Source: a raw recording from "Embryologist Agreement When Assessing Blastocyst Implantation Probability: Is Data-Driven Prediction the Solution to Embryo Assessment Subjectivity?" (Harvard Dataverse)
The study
Embryologists and a model graded videos of human IVF embryos for implantation probability, to examine how far such assessments agree; three embryologists also gave morphological scores. There are no treatment or control groups. This embryo's grades and outcome are not given.

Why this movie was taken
It is one recording of many, collected for grading and not chosen for a particular event. It shows one living embryo in a round microwell of a time-lapse incubator (EmbryoScope-type, inferred). Grey is label-free transmitted light at one focal plane; the large ring is the well wall. 572 frames, about 15 min apart, run from 0.2 to 143.1 h on the instrument's clock (zero inferred to be insemination); frame 100 = 25.0 h, 300 = 75.0 h, 500 = 125.1 h. Insemination method, culture conditions and pixel size are unknown; time labels are blanked. Made from compressed video, shrunk, with fixed contrast and no registration; abrupt whole-field changes of position, focus or brightness are probably instrumental.

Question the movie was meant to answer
How does this embryo's appearance change over the recording, when, and what could an observer use to grade it?

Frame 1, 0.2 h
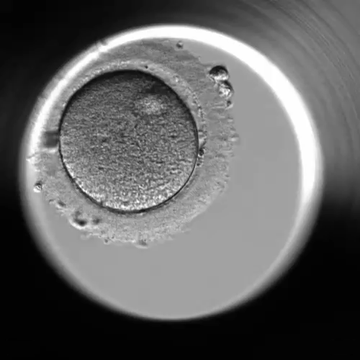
The system is a human egg at the start of development: one very large cell enclosed by the zona pellucida, a glycoprotein coat that holds the later blastomeres together until hatching. Sperm entry normally triggers calcium oscillations that release the egg from meiotic arrest. It then extrudes a second polar body, forms maternal and paternal pronuclei and begins cleavage, running mainly on stored maternal RNA and protein until the embryonic genome takes over around the 4- to 8-cell stage. Compaction, cavity formation and separation into inner cell mass and trophectoderm should follow by days 5 to 6. The recording lets an observer grade the timing and symmetry of these steps, fragmentation and blastocyst quality.

At 0.2 h the cell is undivided, with evenly granular cytoplasm, a smooth cortex and no pronuclei, as expected if the clock starts at insemination. It nearly fills the zona, leaving little perivitelline space; the small body at one edge could be a polar body, but I cannot confirm it. A paler cytoplasmic patch near the cortex may be an organelle-poor region or clustered smooth ER. The zona's ragged outer surface carries a few probable cumulus-corona remnants. Such extensive stripping this early suggests ICSI, though fertilization itself is not yet visible.

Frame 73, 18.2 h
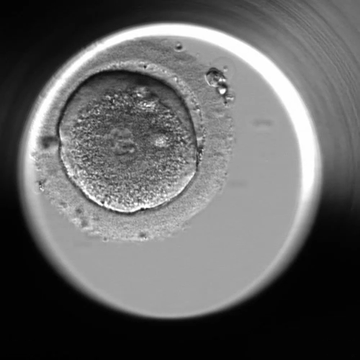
The egg has very probably been fertilized and become a zygote, with its contents reorganizing around forming pronuclei. Until 9.2 h its cytoplasm stays almost uniformly granular; it coarsens by 12.2 h, and by 15.2 h the granules have withdrawn from much of the cortex, leaving a clear, uneven halo still present at 18.2 h. In human zygotes, the sperm centrosome is thought to organize microtubules along which dynein draws organelles and pronuclei inward, so mitochondria probably crowd around the center here.

Faint rounded outlines appear centrally at 15.2 h and form a tighter, clearer cluster by 18.2 h, consistent with apposed pronuclei containing nucleoli, but overlap still prevents a secure count of two. A second pale patch appears beside the original at about 4 h and drifts deeper, ending beside the forming pronuclei. The original patch breaks into separate spots at about 8 to 8.5 h, and two of these later sit at the edge of the cortical halo. The second patch appears when a second polar body could be extruded, so a polar body lying over the egg is possible. Splitting and inward drift fit organelle-poor cytoplasm, such as clustered smooth ER, at least as well. Cleavage has not begun.

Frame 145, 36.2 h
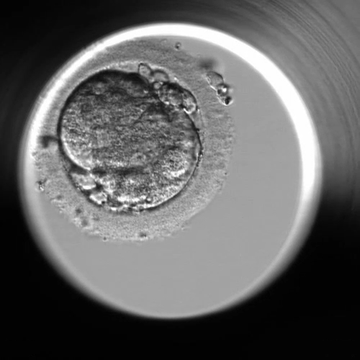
The zygote shows two pronuclei, enters its first mitosis and cleaves, shedding cytoplasmic fragments as it does so. At 20 to 21 h two rounded pronuclei lie side by side, the larger holding several nucleolus-like bodies and the other one clear one, as expected of normal fertilization. Both persist to 25.2 h, fade at 25.5 h and are gone by 25.7 h, when granules spread back toward the cortex and the cell rounds up. This fits pronuclear envelope breakdown, with organelles released from their central clustering and mitotic cortical tension rising. The pale patch beside the pronuclei blurs at the same moment, which fits organized cytoplasm better than a polar body on the surface.

A cleavage furrow cuts in at 29.0 h, about 3.5 h after breakdown, and large blastomeres then overlap amid small marginal blebs. By 33.2 h two similar-sized blastomeres are clear. Fragments probably pinched off as the actomyosin cortex deformed around cytokinesis; whether any carry chromosomes is unknown.

By 36.2 h the blastomeres have shifted and fragments cluster at two sides. A rounded granular area within the lower region could be a fragment or small cell, so overlap prevents a firm count; a second division is not established. Cleavage timing looks ordinary, but fragmentation would lower a morphological grade.

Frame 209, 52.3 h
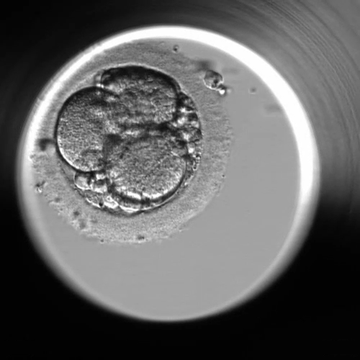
The embryo has gone through its second round of cleavage, giving three clear large blastomeres and possibly a hidden fourth. Two smooth, similar-sized blastomeres are plain at 39.0 h, so the rounded area at 36.2 h was probably a fragment or overlapping cytoplasm rather than an extra cell. By 41.5 h the upper one appears to have split in two. The lower one now shows a much smaller profile, which suggests it divided too, with a daughter out of focus. Cleavage partitions the egg's cytoplasm without growth, so each cell gets smaller.

No further division is evident through 52.3 h. Blebs crowd the uppermost blastomere from 44.2 to 49.5 h, yet its outline is smooth again at 52.3 h. Some were probably transient blebs, pushed out where cortical actomyosin detached from the membrane and later retracted, although fragments may simply have shifted. The groups near the original cleavage plane persist, so they are probably detached anucleate fragments. A grader would note ordinary timing, an uncertain cell count and substantial fragmentation.

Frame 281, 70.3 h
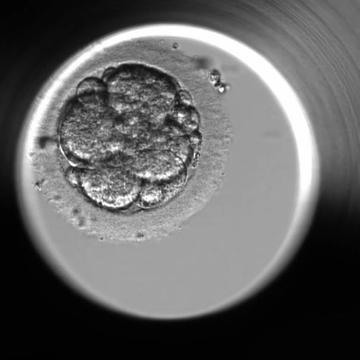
The embryo has continued cleaving asynchronously into a larger set of smaller blastomeres. The large lower cell elongates at 54.5 h, furrows at 55.0 h and has become two by 55.5 h, so this division is seen directly and makes four clear profiles. It could begin the third round, or be a delayed second division, since the hidden fourth cell I proposed was never confirmed. From about 60 to 61 h one of the two daughters changes shape and more overlapping profiles appear, including a smaller one beneath the lower pair; the arrangement then changes little. I estimate about six cells at 70.3 h, possibly more.

Individual cell cycles probably drift apart because there is little growth or checkpoint control to synchronize them. Embryonic transcription normally takes over at about this stage, but that cannot be seen here. The outer outlines remain scalloped, so compaction is not established; blurred central borders may simply reflect overlap. Fragments persist at one flank, and rounded bodies between the left and upper cells enlarge or move into view. A grader would note acceptable but not fast day-3 progress, uneven cells and continuing fragmentation.

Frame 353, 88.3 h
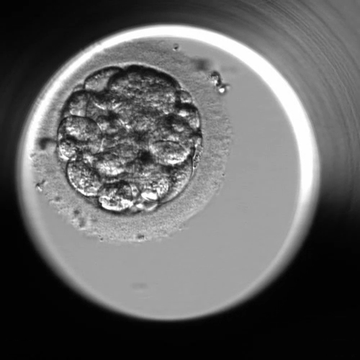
The embryo paused for much of this interval, then went through a burst of cleavage. Its large blastomeres barely change from 70.3 to 79.3 h. By 82.3 h the left cell has become lumpy and begun to break up, and the broad right-hand mass has separated into two. By 85.3 h several smaller cells replace the left blastomere, and by 88.3 h the lower cell has also given way to smaller ones. Such large cells at 79.3 h suggest the embryo was still at the lower end of my earlier cell estimate.

I now see roughly a dozen or more profiles, but not all need be nucleated cells. The left blastomere yields several unequal pieces within hours, which could reflect successive divisions, fragmentation during cytokinesis or an abnormal multi-way division. The upper blastomere stays large, so its cycle is probably delayed or arrested.

Boundaries are sharper, so E-cadherin-based compaction has not visibly begun; cells often loosen as they round for mitosis. A grader would note the long pause, uneven cells and a somewhat late morula transition.

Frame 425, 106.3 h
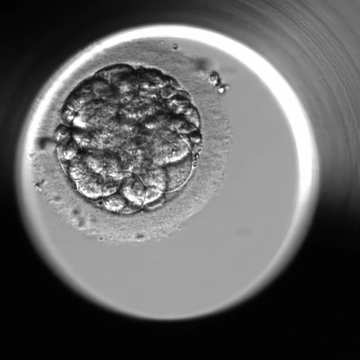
The embryo is still cleaving in fits and starts, with only a tentative hint of compaction. After the earlier burst, the lower cells settle into rounder, smoother profiles by 94.3 to 97.3 h, probably relaxing into interphase, and the arrangement then barely changes through about 102 h. Between 102.1 and 102.6 h the large upper blastomere gives way to many small, unequal bodies along that flank. Its abrupt breakup could be a delayed division with heavy blebbing, abnormal multi-way cleavage or outright fragmentation of an arrested cell; the nuclei cannot be seen, so whether it resumed its cycle is open. By 106.3 h a lower cell has become subdivided by new clefts, probably through division.

Borders in the central mass are now blurred, which could be early, patchy E-cadherin-mediated adhesion or just overlap. Many small cells or fragments remain outside it. The pale, thin-edged area at the lower flank was already present at 88.3 h and is finely granular, so I would not call it a blastocoel. Human embryos often start cavitating by about this time, so a grader would note delay, unevenness and incomplete compaction.

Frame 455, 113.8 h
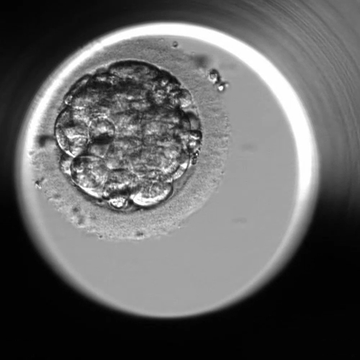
The embryo now appears to be compacting, late and incompletely. Through 108.8 h its cells still shift and bulge separately. The pale lower-flank area rounds into the neighbouring cell profiles, supporting my view that it was not a blastocoel. From 110.1 to 112.6 h the cells merge into broader masses with fewer clefts, and the lower flank draws back from the zona, leaving a narrow space that persists at 113.8 h. Work on human embryos attributes such compaction mainly to rising actomyosin tension at the outer, cell-free surface, with E-cadherin holding cells together as contacts widen, so that is the likely driver here.

Several rounded cells and many small bodies remain outside the mass, probably excluded cells and fragments. By 113.8 h a sharp circular outline has appeared inside the left side. It could be a vacuole, a first small fluid pocket or an overlapping cell, so cavitation is not established. A grader would note partial compaction, delayed for day 5, with substantial exclusion.

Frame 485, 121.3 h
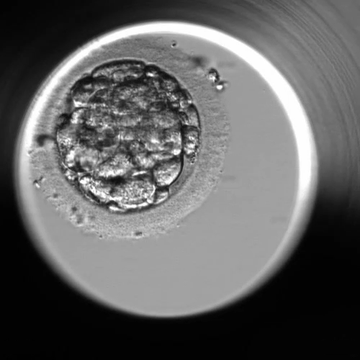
The embryo pulls its main mass together, makes a first brief attempt at cavitation and loses it again. From 115.1 h the outer cells flatten and their scalloped borders merge into a long, smooth edge, most clearly on the right flank, with small cells and fragments left squeezed beneath the zona. Continued cortical tension and widening adhesion probably drive this. In human embryos such partial compaction was found in all blastocysts with abnormal early cleavage in one series [PMC10772106], although chromosomes are not visible here.

From about 116 h clear clefts open between the inner cells. By 117.6 to 118.6 h they are sharp-edged spaces crossed by thin borders, and the cells beside them are drawn to points at the right wall, as expected if fluid is collecting between sealed cells. Within one 15-minute interval, at 118.8 h, the spaces vanish and the mass is granular and plump again, while the zona and well do not move. Such sudden loss fits leakage from an immature seal.

The circular outline on the left enlarges until about 117.6 h, fades by 120.1 h, and a similar ring returns from 120.6 to 121.1 h, so a cell or vacuole drifting through focus fits better than a pocket that emptied. By 121.3 h the lower-right cells bulge separately, through mitotic rounding or relaxed compaction. A grader would see a delayed, partially compacted day-5 morula that cavitated only briefly.

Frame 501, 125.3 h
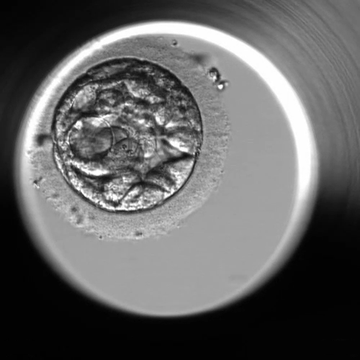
The embryo is cavitating again, and this time more extensively: fluid is collecting between its cells, and the outer layer is being pressed outward into an early trophectoderm. A rounded outline appears left of center at 122.6 h and sharpens by 123.3 h. By 124.1 to 125.3 h, clear spaces and overlapping curved outlines spread toward the center, probably several pockets joining into a blastocoel, though some curves could be vacuoles or cell borders.

In other mammalian embryos, Na⁺/K⁺-ATPase drives salt inward and water follows, while tight junctions hold the fluid in. Pressure would explain why the scalloped rim smooths, the gap beneath the zona closes, the overall profile widens by about 3% and the lower cells become stretched wedges. Peripheral fragments are flattened or hidden rather than demonstrably incorporated.

The loosening at 121.3 h was therefore short-lived, and the pockets that emptied at 118.8 h were a false start, probably because the epithelial seal was not yet complete. A grader would call this an early, somewhat delayed blastocyst; no inner cell mass is secure yet.

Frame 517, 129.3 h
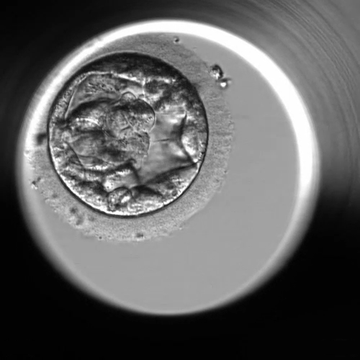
The blastocoel is opening decisively, turning the early blastocyst into an expanding one. A small wedge of clear fluid beside the right wall at 125.3 h widens steadily into a broad lumen by 129.3 h. The embryo grows about 7% wider, roughly 20% in volume if spherical, and the zona thins slightly. Net fluid entry is therefore outpacing leakage, so the epithelial seal is probably holding. Wall cells around the lumen are drawn into points, probably where adhesive junctions resist pressure. The thin line across it could be a cell border seen face-on or a cytoplasmic strand.

A pale compartment at the upper left also enlarges, perhaps a second pocket or a stretched cell. Rounded cells gather at the cavity face of the central-left mass from 128.1 h, giving a candidate inner cell mass, but overlapping trophectoderm or excluded cells could look similar. The round body at the lower rim may be a dividing cell or a fragment.

Because the lasting lumen opened on the right, the left-sided outline may have been a vacuole or cell rather than the blastocoel's origin.

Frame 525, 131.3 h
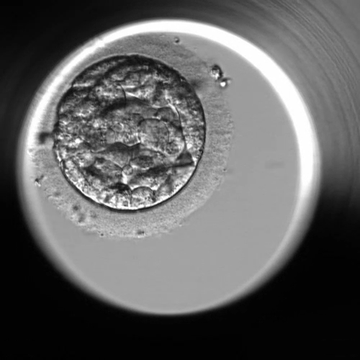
The blastocyst collapses in two abrupt steps with a partial refill between them, losing almost all visible blastocoel over about 1.5 h. The lumen is intact at 129.6 h; one frame later, at 129.8 h, the central-left cells bulge across it, the upper-left compartment is squeezed and the embryo is about 4% narrower. From 130.1 to 130.8 h it regains about 1.5% in width, the right-hand wedge squares off and the upper-left compartment reopens, so pumping evidently continued. The second drop falls between 130.8 and 131.1 h: the lumen nearly vanishes, the pale compartment closes and the stretched wall cells recoil into rounded profiles, with a scalloped left edge. The embryo ends about 5% narrower than before, roughly 15% in volume if spherical.

Loss within 15 minutes points to a leak rather than slowed pumping. Probably a junction opened under pressure, perhaps where a trophectoderm cell divided or contracted, and cortical tension expelled the fluid. Refilling between the steps suggests that the leak closed briefly and then reopened, so the seal I thought was holding had failed, at least temporarily.

By 131.3 h the left edge is smoother, but refilling is not established. The candidate inner cell mass can no longer be distinguished. Pooled studies link spontaneous collapse to lower ongoing pregnancy rates, though it occurs in about a third of blastocysts [PMC10546075].

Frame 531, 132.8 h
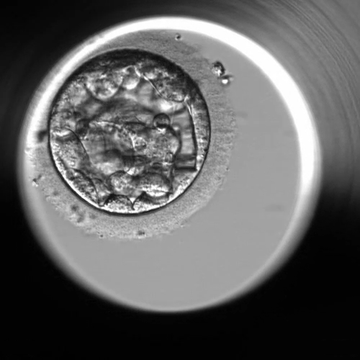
The blastocyst re-expands, recovering from its collapse in about 1.5 h. Fluid returns first as narrow clefts on the right and beneath the upper wall by 131.8 h. The right cleft then widens steadily, and by 132.6 to 132.8 h clear spaces surround much of a central cell mass. The embryo grows about 7% wider, roughly 20% in volume if spherical, reaching or slightly passing its pre-collapse size, and the scalloped left edge becomes smooth. The trophectoderm has therefore probably resealed its leak while ion pumping continued. This refill outpaces the first expansion, perhaps because the wall and zona had already been stretched.

The wall is taut and thin on the right, but plump cells still bulge inward above and below, so trophectoderm flattening is uneven. The central mass persists as a better inner cell mass candidate, though wall cells above or below the focal plane could overlap it. A grader would weigh the rapid recovery against the collapse.

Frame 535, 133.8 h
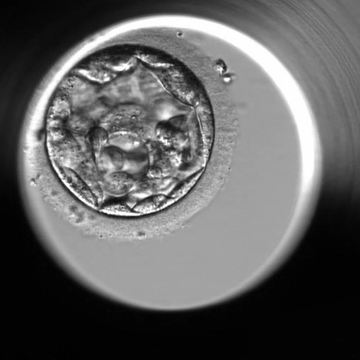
The blastocyst keeps expanding past its pre-collapse size, and its trophectoderm stretches into a thinner sheet. The embryo widens steadily by about 5%, roughly 15% in volume if spherical, so fluid entry still exceeds leakage and the reseal appears to be holding. Plump upper wall cells flatten into wedges joined at sharp points by 133.6 h, and the lower cells become thin lenses, as expected if pressure pulls against cell junctions and actomyosin.

The cavity opens above, but the central mass loses its compact outline. By 133.6 h its right part has become separate rounded bodies that crowd the right-hand cleft, while a club-shaped cell or strand stands out on the left by 133.8 h. These may be weakly adherent cells, excluded cells or fragments pulled apart as the lumen grows. Between them lies a clear compartment with a bright curved upper edge, and a finely granular cap sits directly on that edge from about 133.3 h. Granular cytoplasm over a clear space would fit a vacuolated cell, though a fluid pocket or a wall cell seen face-on could look similar.

I called this mass a better inner cell mass candidate; its loosening now weakens that. A grader would credit the expansion but not a cohesive inner cell mass.

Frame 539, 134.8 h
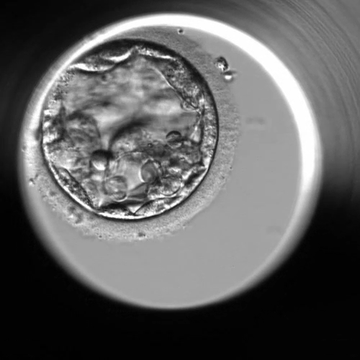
The blastocyst keeps inflating, and its smaller lumen spaces give way to one dominant blastocoel, with the inner cells displaced toward the lower side. It widens steadily by another 5%, roughly 15% in volume if spherical, so the reseal still appears to hold. The zona's outer edge hardly moves while its visible thickness shrinks, consistent with the coat being stretched and compressed from within. Lower wall cells flatten further, but the upper ones stay thick.

The wall cells keep their places, so whole-embryo rotation is unlikely to explain the inner rearrangement. The granular cap seen at 133.8 h rounds into a smooth dome by 134.3 h, separates from the left-hand cells and sits lower by 134.8 h. The clear, curved-edged space stays beneath it, so the two probably belong together, as one cell with a large vacuole or a cell draped over a fluid pocket, rather than forming an inner cell mass. A broad, blurred mound remains against the left wall and is another candidate, but it lies out of focus. The club-shaped body loses its visible tail and becomes a sphere, suggesting a tethered cell or fragment that detached or retracted. Other loose spheres remain, so a grader still could not score a cohesive inner cell mass.

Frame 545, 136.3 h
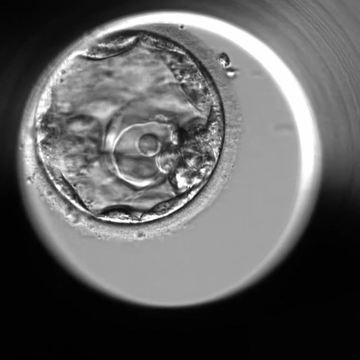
The blastocyst keeps inflating while its inner contents rearrange into thin-walled, fluid-filled compartments beside a granular cell clump. It widens by about 7%, more than 20% in volume if spherical, and the zona thins again as its inner face moves outward, so the seal is still holding.

Through 135.3 h the granular dome persists. By 135.6 h it has cleared and granular material is gathered against the lower-right wall; two clear compartments are stacked there by 135.8 h and sharply outlined at 136.1 h. By 136.3 h they are replaced by a ring within a fainter ring, through fusion, turning or overlap. They may be swollen, vacuolated excluded cells, or secondary pockets enclosed by sealed epithelium. Free spheres shift among them, and one now lies in or over the ring.

The clearing of the dome further weakens it as an inner cell mass. The lower-right clump and the blurred mound on the left wall are the remaining candidates, but loose cells, debris or wall cells seen face-on could look the same, so a grader would favor expansion over inner cell mass quality.

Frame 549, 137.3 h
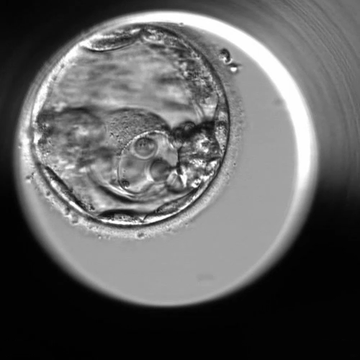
The blastocyst continues to inflate, widening by about 5% (roughly 15% in volume if spherical), so the epithelial seal is still holding. The zona thins again, and fine strands stretch between the upper-right wall cells and their neighbours, probably contacts drawn out under tension.

Inside, the ring-shaped compartment briefly becomes angular and patchy at 136.6 h, then rounds up by 136.8 h, so it deforms without emptying. A finely granular crescent emerges above it and broadens into a smooth dome by 137.3 h. Granular cytoplasm capping a clear, thin-walled space would fit one large cell with a giant vacuole, or a flattened cell wrapped around a fluid pocket; a cell overlapping it in depth is also possible. A second sphere comes from beside the clump to lie in or over the compartment, probably an excluded cell or fragment.

The dome I thought had cleared at 135.6 h may therefore only have turned or left focus. The lower-right clump stays against the wall but remains coarse, so inner cell mass quality is still hard to score.

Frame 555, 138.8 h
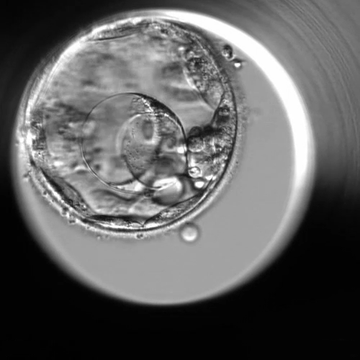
The blastocyst keeps inflating, widening about 6% (roughly 20% in volume if spherical), so its seal still holds as the zona thins. A clear sphere appears just outside the lower-right zona at 138.3 h and enlarges through 138.8 h. It is probably a bleb from trophectoderm or trapped fragments, squeezed by blastocoel pressure through a narrow gap, perhaps an ICSI track. That could precede hatching, but no cell is seen crossing, and drifting debris remains possible.

Inside, the granular dome clears by 137.6 h into a large, thin-walled sphere with granules pressed into a cap on one side. The neighbouring ring elongates and becomes granular by 137.8 h, then the two overlap in depth. This favors two turning, vacuolated cells, probably excluded ones, over the single vacuolated cell I suggested, although sealed fluid pockets would look similar.

The coarse clump stays fixed against the right wall, and a broader mound stays fixed against the left wall but out of focus. Either could be the inner cell mass; the mound's attachment and smooth outline suit it, yet neither can be graded in this focal plane.

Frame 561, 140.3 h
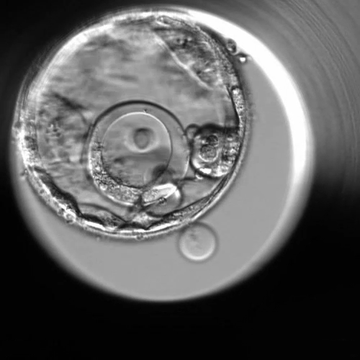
The blastocyst keeps inflating, widening by about 6% (roughly 20% in volume if spherical), so fluid entry still exceeds leakage. The body outside the zona roughly doubles in diameter at a fixed site and gains faint specks. Drifting debris is now unlikely; a pressure-fed bleb squeezed through a gap fits better. No nucleus or cell is seen crossing, so this is not yet secure hatching.

Inside, two clear compartments share one smooth outer contour at 139.1 h, separated by a bowed partition with a wedge of cytoplasm above. Granular cytoplasm then spreads around the left side, and by 140.3 h the view is a ring within a ring. My two-cell reading therefore weakens: one excluded cell with two giant vacuoles, turning until they overlap, fits better, though two adherent cells remain possible.

From 139.6 h the coarse clump rounds into a sharply bordered mass as the wall above it thins. It is more compact, but its rounded inclusions could mean degenerating or fragment-filled cells, so a grader still lacks a convincing inner cell mass.

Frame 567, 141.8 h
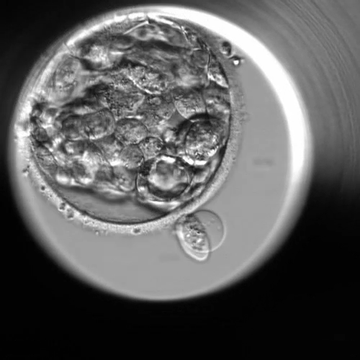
The blastocyst inflates further, then collapses again, faster and more completely than at 131 h. It widens by about another 6% up to 141.4 to 141.6 h, its largest size, with the trophectoderm and zona very thin. Between 141.6 and 141.8 h almost all visible blastocoel disappears. The stretched trophectoderm recoils into plump, granular cells packed across the former lumen, and a gap opens beneath the lower zona. The zona's inner face narrows by more than a tenth from its peak and the coat thickens, showing elastic recoil once pressure falls. Loss this abrupt implies a ruptured seal, perhaps because a wall under growing strain gave way.

Before this, a granular lobe appears beside the clear external bleb at 140.6 h and elongates from the zona through 141.6 h. It probably contains cytoplasm or a cell squeezed through a narrow breach, strengthening the case for early hatching, though no nucleus is secure. That site may have leaked. Both external bodies persist, so they were probably not openly connected to the blastocoel.

The large inner compartments also vanish or become hidden, so fluid pockets regain plausibility against my vacuolated-cell reading. The right-hand clump remains. A grader would note many wall cells, but still no convincing inner cell mass.

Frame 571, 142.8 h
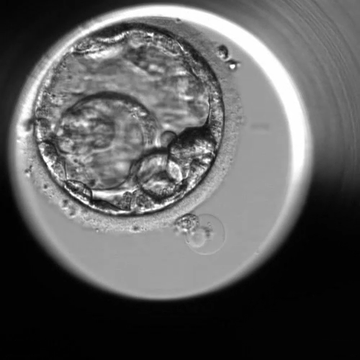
The blastocyst re-opens its blastocoel within about an hour of the latest collapse, so the trophectoderm has probably resealed while ion pumping continued. A small clear space appears centrally at 142.1 h, widens by 142.3 h and is broad by 142.8 h, as the plump wall cells flatten again. Until 142.6 h the zona's inner face still narrows, by about 6%, and the coat thickens, so the gap beneath it closes from both sides. By 142.8 h the profile has begun to widen slightly, which suggests that refilling now presses on the zona again, although the embryo remains well below its peak size.

The big ring-within-a-ring compartment re-emerges from 142.6 h with granules on one side. It was more likely hidden than emptied, which restores my vacuolated-cell reading, though a refilled pocket is possible.

Outside, the granular lobe shortens into a clump by 142.3 h. By 142.8 h the clear bleb's rim has faded and a small sphere with specks overlaps it. Retracting or degenerating material fits, weakening early hatching. The coarse clump stays anchored to the right wall, but a grader still lacks a convincing inner cell mass.

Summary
A human embryo divides a large stored egg into cells without growth, then seals an outer epithelium, pumps in fluid and presses against its zona. This embryo's pronuclei appeared by about 15–18 h, were clearly two at 20–21 h and vanished at 25.5 h. It first cleaved at 29 h and had three or four large cells from 41 h and four clear ones by 55.5 h. Cleavage became asynchronous, pausing at 70–79 h before a burst at 82–88 h and late breakup of one blastomere at 102–103 h. Fragments persisted through cleavage, and small bodies remained later.

Partial compaction from 110 h left cells and fragments outside the main mass. Small fluid spaces opened at about 116–118.6 h and were lost at 118.8 h; cavitation resumed at 122.6–125 h and a broad lumen opened by 129.3 h. It collapsed in two abrupt steps at 129.6–131.1 h, refilled by 132.8 h, then widened by about half to a peak at 141.6 h while wall cells and zona thinned. A larger collapse at 141.6–141.8 h was followed by reopening by 142.8 h. Such loss and recovery probably reflect seal failure and resealing under continued ion-driven fluid transport, though neither junctions nor pumps were visible. Material emerged outside the zona from 138.3 h, without secure hatching.

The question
The movie answers the question partly. It clearly shows change from one cell (0.2 h) to an uneven, fragmented cleavage embryo (88.3 h), an early cavity (129.3 h) and an expanded blastocyst (136.3 h). An observer could grade two pronuclei, ordinary early timing, the long pause, fragmentation, late and incomplete compaction, cavitation on day 5 after a false start, strong expansion, and two blastocyst collapses with recovery. The trophectoderm forms a continuous-looking but uneven wall. The inner cell mass cannot be scored securely: the right-hand clump is coarse and overlaps other bodies, and a broad mound on the left wall stays out of focus. Exact cell counts and chromosomes are also unresolved, and without the outcome, implantation prediction cannot be tested.

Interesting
First, large spheres with clear interiors and granules on one side turn inside the blastocoel from about 136 h, perhaps already from 133 h, and reappear after the last collapse. They are probably vacuolated, excluded cells (moderate to low confidence), though sealed fluid pockets could look alike. Membrane, nuclear and lineage labels in z-stacks would distinguish them.

Second, a clear body grows at a fixed site outside the zona from 138.3 h, joined by a granular lobe from 140.6 h. Both outlast the last collapse, but the lobe shrinks to a clump and the clear body fades at 142.8 h and is almost gone at 143.1 h. Material squeezed through a small breach, perhaps an ICSI track, is likely (moderate confidence); its cellular identity is uncertain. Insemination records, nuclear and membrane staining and zona imaging would test this.

Third, the blastocyst refilled faster after the 131 h collapse than during first expansion. A pre-stretched wall and zona might offer less resistance (low confidence), or pumping may have increased. In donated research embryos, volume and pressure measurements, tracer leakage and Na⁺/K⁺-ATPase inhibition could separate these explanations.

